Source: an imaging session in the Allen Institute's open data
# Somatostatin cells in visual cortex follow a mouse's stops and starts

The mouse in this session was supposed to lick when a picture changed. Judged by its score, it was guessing. Its legs knew better. It ran for most of the hour and braked sharply at most of the changes that caught it running, including many that were scored as misses. It also stopped at other moments, about 400 times in all, typically for less than a second and often around a lick.

All this stopping and starting shows how quickly inhibitory cells in the visual cortex follow behaviour. Ten somatostatin-expressing (Sst) inhibitory neurons responded nearly three times more strongly to a picture when the mouse was running than when it stood still, and they moved between the two levels within about a second. Running without a picture did almost nothing. To respond strongly, these cells needed both something to see and an animal on the move. They also had clear preferences among the pictures, and only two of the ten responded clearly more when the picture changed.

## The circuit and the experiment

Other work has established the outline of the circuit. Sst cells in the upper layers of primary visual cortex collect excitation from pyramidal neurons over a wide area and send inhibition back, largely onto dendrites. They respond well to large stimuli (Adesnik et al., 2012). They inhibit, and are inhibited by, a second class of interneuron, the VIP cells, which favour weak stimuli (Millman et al., 2020). Experience shifts this balance. Familiar stimuli recruit Sst cells more than novel ones (Hayden et al., 2021), and in the task used here familiar pictures suppress VIP cells (Garrett et al., 2020).

This recording comes from the familiar end of that process. The mouse, a five-month-old male, was held by the head above a running wheel and had seen the same eight natural photographs in 47 earlier sessions. A picture appeared for a quarter of a second every three quarters of a second and repeated until another replaced it. A prompt lick after a change earned water. A premature lick postponed the change, as happened on two thirds of trials. About 4% of flashes were left out, which the mouse had met in only one earlier session. Five minutes of grey screen came before and after the hour-long task, and ten showings of a 30-second film ended the session.

The Sst cells lay 275 micrometres deep in primary visual cortex and carried the calcium indicator GCaMP6f, read out with a two-photon microscope. A response here means the extra fluorescence that a flash produces, beyond what lingers from the previous flash, as a percentage of resting brightness. A little screen light reached the microscope. It confirmed the stimulus timing and was removed along with the glow of the surrounding tissue. Ranges in brackets are 95% confidence intervals.

## Running nearly triples the response to a picture

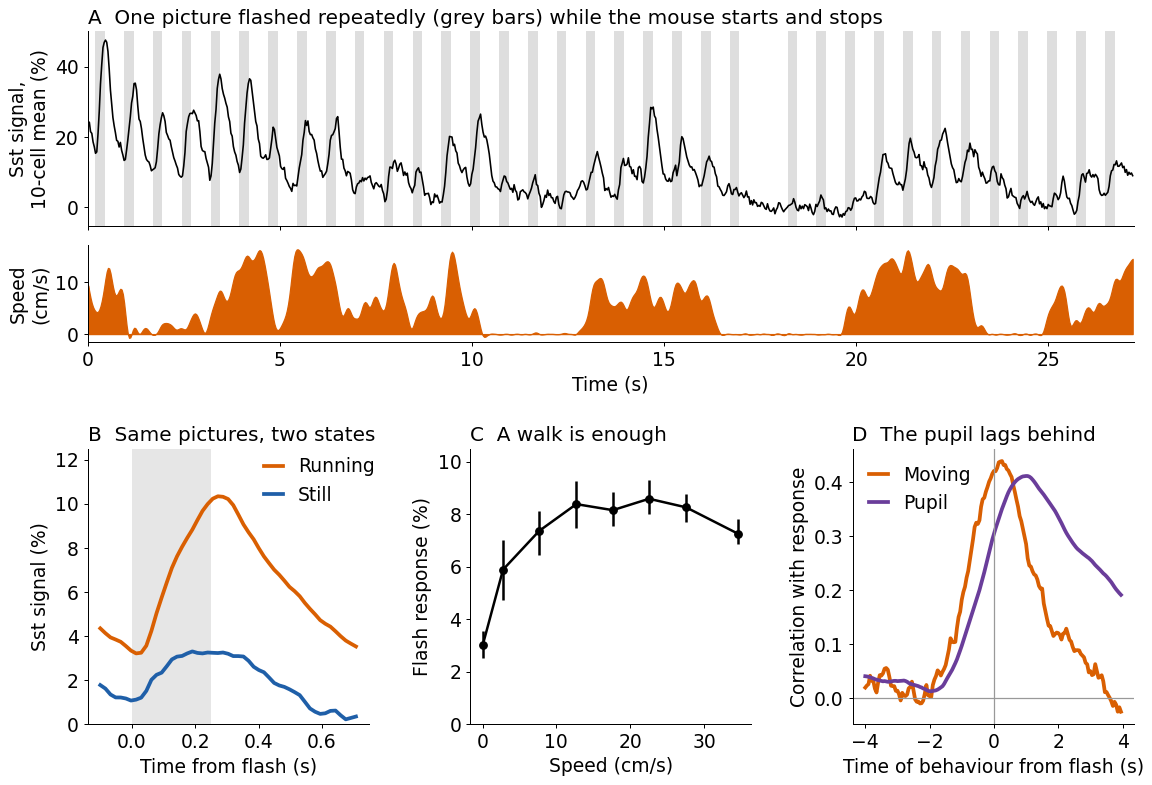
The cells began responding to their best pictures 60 to 120 milliseconds after onset, and most peaked just after the picture vanished. The size of the response depended on what the legs were doing (panels A and B). For the same pictures, it averaged 7.8% during running and 2.9% during stillness, a factor of 2.7 (2.3 to 3.4). All ten cells went the same way. Stillness here mostly means brief pauses, not prolonged rest.

The cells cared more about whether the mouse moved than about how fast (panel C). A shuffle of 1 to 5 centimetres per second already doubled the response. It reached its ceiling at 10 to 15 centimetres per second and fell slightly above 30.

Movement can fool a microscope, so these comparisons use only the half of the flashes during which the brain held steady. The response during stillness stayed at 27 to 38% of the running response when the two states were matched for brain position, gaze direction or recent pupil size, or when flashes near licks were excluded. The effect appeared in both halves of the session, more strongly in the second. During the film, running raised activity 1.9-fold for the same scenes.

An influential model, based on recordings in darkness, holds that running excites VIP cells, which silence Sst cells and so release pyramidal neurons (Fu et al., 2014). These cells did the opposite, in agreement with later studies made during visual stimulation (Pakan et al., 2016; Dipoppa et al., 2018). The probable reason is that running strengthens the visual responses of the many pyramidal neurons feeding each Sst cell, and that this outweighs any added inhibition from VIP cells. Familiar pictures, which suppress VIP cells, may tilt the contest further.

## The amplification comes and goes within about a second

The cells kept little memory of recent running. Their responses began to fall as the mouse slowed, to about 70% of the running level just before the wheel stopped. Within 0.4 seconds of the stop they had dropped to 46%. They were at 32% over the rest of the first second, and longer pauses lowered them no further. Recovery took about a second. Flashes in the first half second after a restart, while the mouse was still gathering speed, drew 66 to 90% of the usual running response, depending on how brain movement is allowed for. Flashes in the next half second drew 92%, and later ones the full amount.

Accordingly, the strength of a response correlated with whether the mouse was moving during that flash (0.44), and not at all with whether it had been moving two seconds earlier (panel D). The pupil followed behind. Its size a second before a flash said little about the response (0.10), whereas its size a second afterwards said nearly as much as movement did (0.41). That link mostly reflected stops and starts, since it shrank to 0.10 within steady running.

Cholinergic and noradrenergic axons in cortex are known to lead the pupil by about half a second and one second respectively (Reimer et al., 2016). The Sst response ran ahead of the pupil by a similar interval, but so did movement itself, by 0.7 seconds, so the timing does not single out a transmitter. A reasonable guess is that a fast signal tied to movement sets the cortical response and dilates the pupil in parallel. Neither transmitter was measured, and input from motor pathways would fit too.

## The cells share favourite pictures but remain distinct

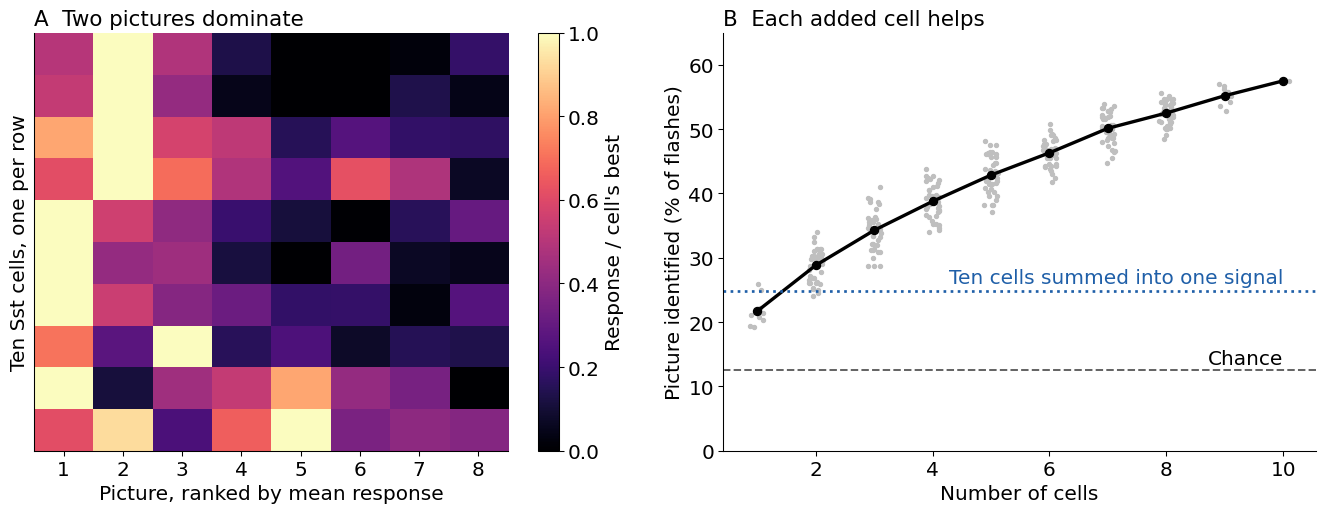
Cells that pool many inputs might be expected to treat all photographs alike. These did not. The strongest picture drove the group four to five times as much as the weakest, and eight of the ten cells preferred one of the same two pictures (panel A). Each cell gave more than half its best response to only one to four pictures. Preferences were stable, with correlations of 0.87 to 0.99 between the first and second half hour. Between different cells they correlated at 0.48 on average, far more than shuffled preferences did.

The differences between cells still carried much of the information. From a single flash held out for testing, one cell identified the picture 22% of the time, five cells 43% and all ten 58%, against a chance level of 12.5% (panel B). The curve was still climbing at ten. Summing the cells into one signal cut accuracy to 25%. On the first flash of a new picture, where lingering calcium from earlier flashes cannot help, accuracy was 43%. Movement mattered here too: with equal numbers of flashes, the cells identified the picture 64% of the time during running and 39% during stillness. The same ten cells told running from stillness 74% of the time, where chance is 50%.

Neighbours were no more alike than distant cells. Over separations of roughly 40 to 310 micrometres, similarity of picture preference was unrelated to distance (rank correlation 0.01). Flash-to-flash fluctuations were shared by nearly all of the 45 pairs, with a mean correlation of 0.25, and showed no reliable decline with distance either. Holding the mouse's state to steady running reduced that correlation to 0.17, so stops and starts account for only part of it.

The likely arrangement is that each Sst cell takes its own sample from a common pool of pyramidal neurons viewing the same part of the screen. A picture rich in contrast or texture at that spot would excite the whole pool, and unequal sampling would give each cell its individuality. The pictures themselves were not available to test this.

## The mouse detects changes that it does not report

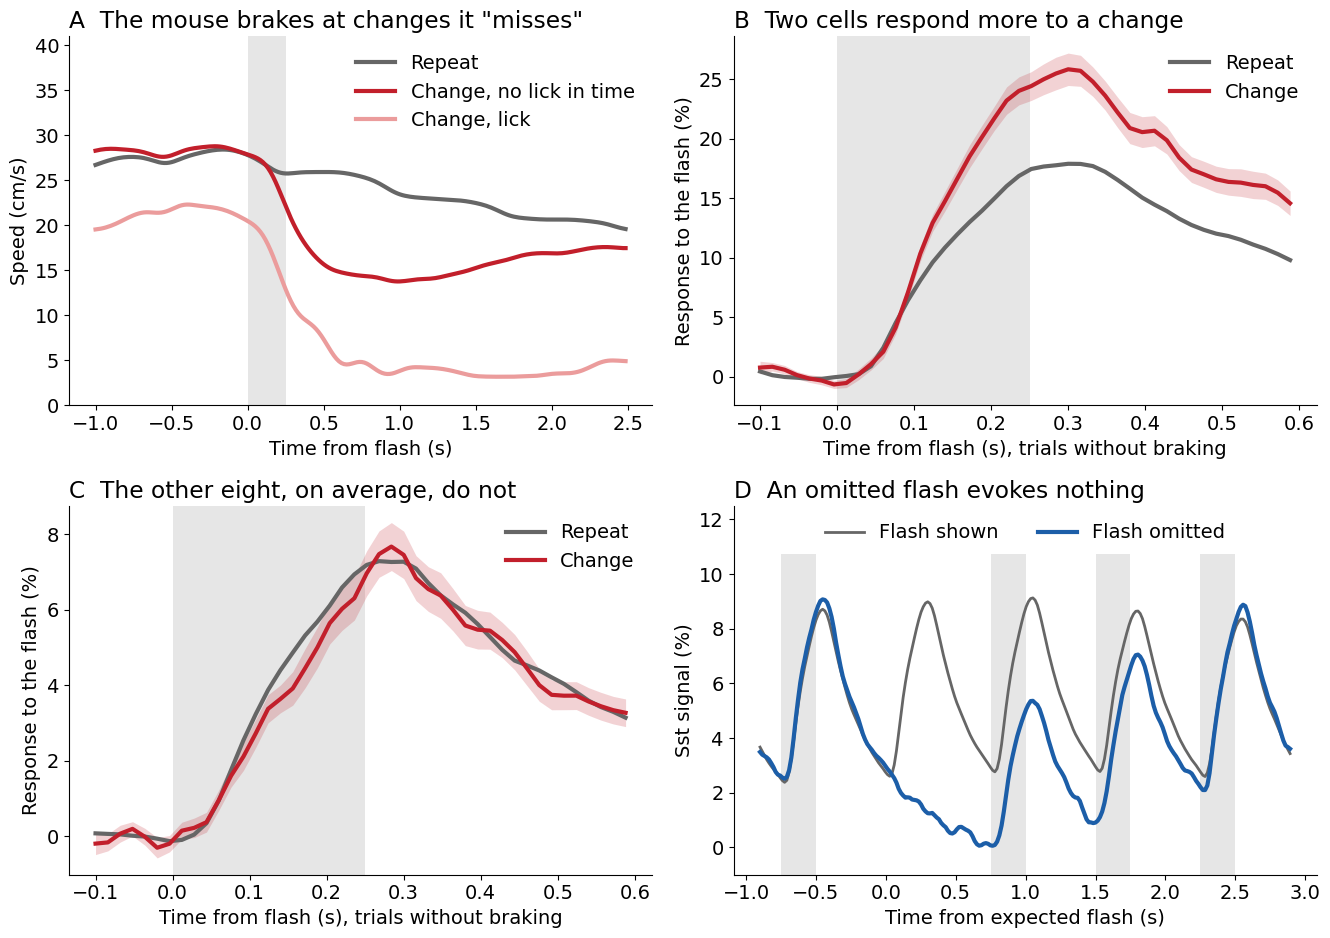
The mouse licked in time for 31 of 232 scored changes (13%) and for 4 of 33 sham changes (12%). Yet when it was running as a change arrived, it lost at least half its speed within a second on 61% of 162 occasions. At comparable repeats it did so on 17%. It braked at 56% of the changes it missed while running (panel A). Some licks seem simply to have come too late: within three seconds the mouse licked after 50% of changes and 38% of comparable repeats. But even with no lick in those three seconds, it braked at 42% of changes against 10% of repeats. Braking was as common late in the session as early.

The reaction was fast. Wheel speed after changes separated from that after repeats at about 180 milliseconds. A small jolt of the brain, presumably from the body bracing, could be detected from about 100 milliseconds, while the Sst responses were still rising.

The visual system had therefore told old from new on many of the missed trials, and the Sst cells identified the new picture on 46% of them. The failure probably lay between detection and licking. Braking may be the first step of a learned approach to the spout, or a simple orienting reaction. Nothing here shows that it requires the cortex.

One hint links it to these cells. Braking ranged from 29% to 82% depending on the incoming picture, and the two favourite pictures of the Sst cells were among the three least likely to stop the mouse. But the third most effective picture for the cells produced the most braking, and eight pictures are too few to establish a relationship.

## Two cells respond more strongly to a change

Taken together, the ten cells responded about equally to a picture when it was new and when it was repeated, with a ratio of 1.07 (0.97 to 1.17). That average hides a split. Two cells responded 40% and 41% more strongly to a change (panel B). Their excess was present 80 to 150 milliseconds after onset, before the wheel slowed. It held in both halves of the session and on changes without braking. By the next flash it had gone in one cell and halved in the other. It was a modest signal: the pair's response to a change exceeded its response to a repeat in 69% of comparisons, after allowing for the picture.

The other eight, as a group, gave 82% of their usual response to a change. On trials without braking they gave 95% (82 to 112%) of it (panel C), although two of them remained about a quarter below their usual level. Part of the suppression therefore seems to come with braking, which withdraws the boost from running and also shifts the tissue by about 9 micrometres. That shift does not explain the two enhanced cells, which still responded about 30% more to a change when the brain held steady.

Slow adaptation was weak. Responses late in a long series of repeats were 15% smaller than those earlier in the series, and 5 to 12% smaller when the mouse ran steadily, depending on which early repeats are compared. Most of these cells thus lose little of their response to a familiar picture, however often it has just appeared.

The two enhanced cells may draw on pyramidal neurons that adapt to a repeated picture and respond afresh to a new one. Sst cells are known to include both depressing and sensitising kinds (Heintz et al., 2022), as well as molecular subtypes with different activity (Bugeon et al., 2022). But these two were also the brightest and most responsive of the ten, where an effect is easiest to see, and two cells cannot establish a subtype.

## A missing picture weakens the next response

When a flash was left out, no cell filled the gap. Across 188 omissions the signal of every cell declined, and the group reached its grey-screen level by the time the next picture was due (panel D).

A longer rest should help a fatigued pathway. Here the next response was instead smaller, at 73% (65 to 82%) of normal, and it had largely recovered one flash later. The mouse often slowed after an omission, but the reduction was the same, to 74%, when it kept moving and the brain held steady. The two change-signalling cells were affected less, at 89% against 62% for the others. The size of the effect depends on allowing for calcium left by the preceding flash. Without that allowance, the group's response was 89% of normal, that of the eight cells 73% and that of the pair 114%, so the weakening is secure only for the eight.

In other mice performing this task, VIP cells ramp up their activity throughout an omission (Garrett et al., 2020). They would be most active just as the next picture arrives, and well placed to hold the Sst cells down. That is a plausible mechanism, though VIP cells were not recorded here. A gap might also let facilitation fade at the excitatory synapses onto Sst cells. Either way, the first picture after a break in the rhythm would meet less Sst inhibition.

## A grey screen quiets the cells and a film reorders them

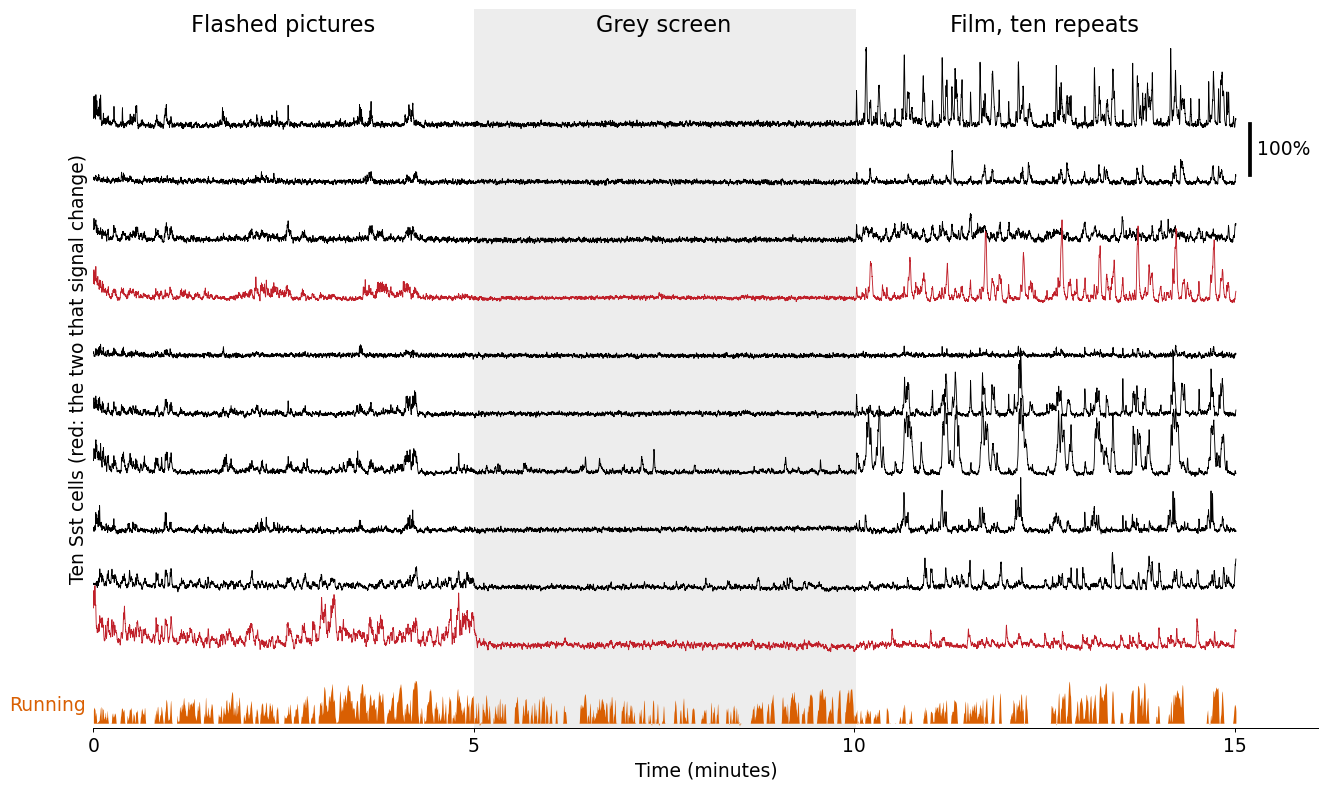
With nothing to see, the cells produced about 0.5 detectable calcium transients per minute each, compared with 4.9 during the task and 17.7 during the film. Pictures filled only a third of the task's time, which could account for most of the gap between the last two rates. Five cells produced no transients in either grey period, and the cells were nearly independent there, with mean correlations of 0.01 and 0.02 in the two periods.

This was no drowsy mouse: it ran through 98% of the first grey period, averaging 30 centimetres per second. In the second, when it both ran and rested, running raised the group's signal by only 0.3 percentage points, within chance, against 3.2 points during the task. Only one cell clearly increased its activity. Dipoppa and colleagues found that running raised the activity of most Sst cells on a grey screen, so this small sample differs from theirs. Sparse firing could have escaped detection here.

The film drove most cells harder than the flashes did. Nine reached higher peaks than for their best picture, and the median across all ten was 2.8 times as high. Some of that is expected, because calcium accumulates during a sustained stimulus and a film offers many more scenes than eight. All ten followed the film reproducibly, with correlations between showings of 0.30 to 0.81. Pairs with similar picture preferences tended to follow it similarly (rank correlation 0.51), and here nearer pairs were modestly more alike.

Accumulation cannot explain the reversal among cells. The cell most active during the last five minutes of flashes, one of the two that signalled change, fell from 22% above its grey-screen level to 3% during the film. Another rose from 2% to 19%. The first may favour abrupt onsets or the familiar pictures, and the second motion or sustained texture. Or the film may simply have placed better features in one cell's part of the screen than in the other's. In either case, which Sst cells dominate depends on what is being shown.

## What the session suggests

These are ten cells in one mouse, and their effects on other neurons were not measured. Within that limit, Sst activity looks like the product of two things: how well the scene suits a cell's inputs, and whether the animal is moving at that moment. If their output follows their calcium, dendritic inhibition is strongest when the mouse runs while viewing an effective scene, and it eases within a second whenever the mouse stops.

A change of picture did not by itself quiet the group. Averaged over all changes, the cells gave 107% of their usual response to the new picture and 97% to its next flash. When the mouse braked, however, that next flash drew only 73%, and the one after was back to normal. The animal's own reaction may therefore loosen this inhibition briefly after something new appears. Whether the cortex makes use of that moment is an open question.

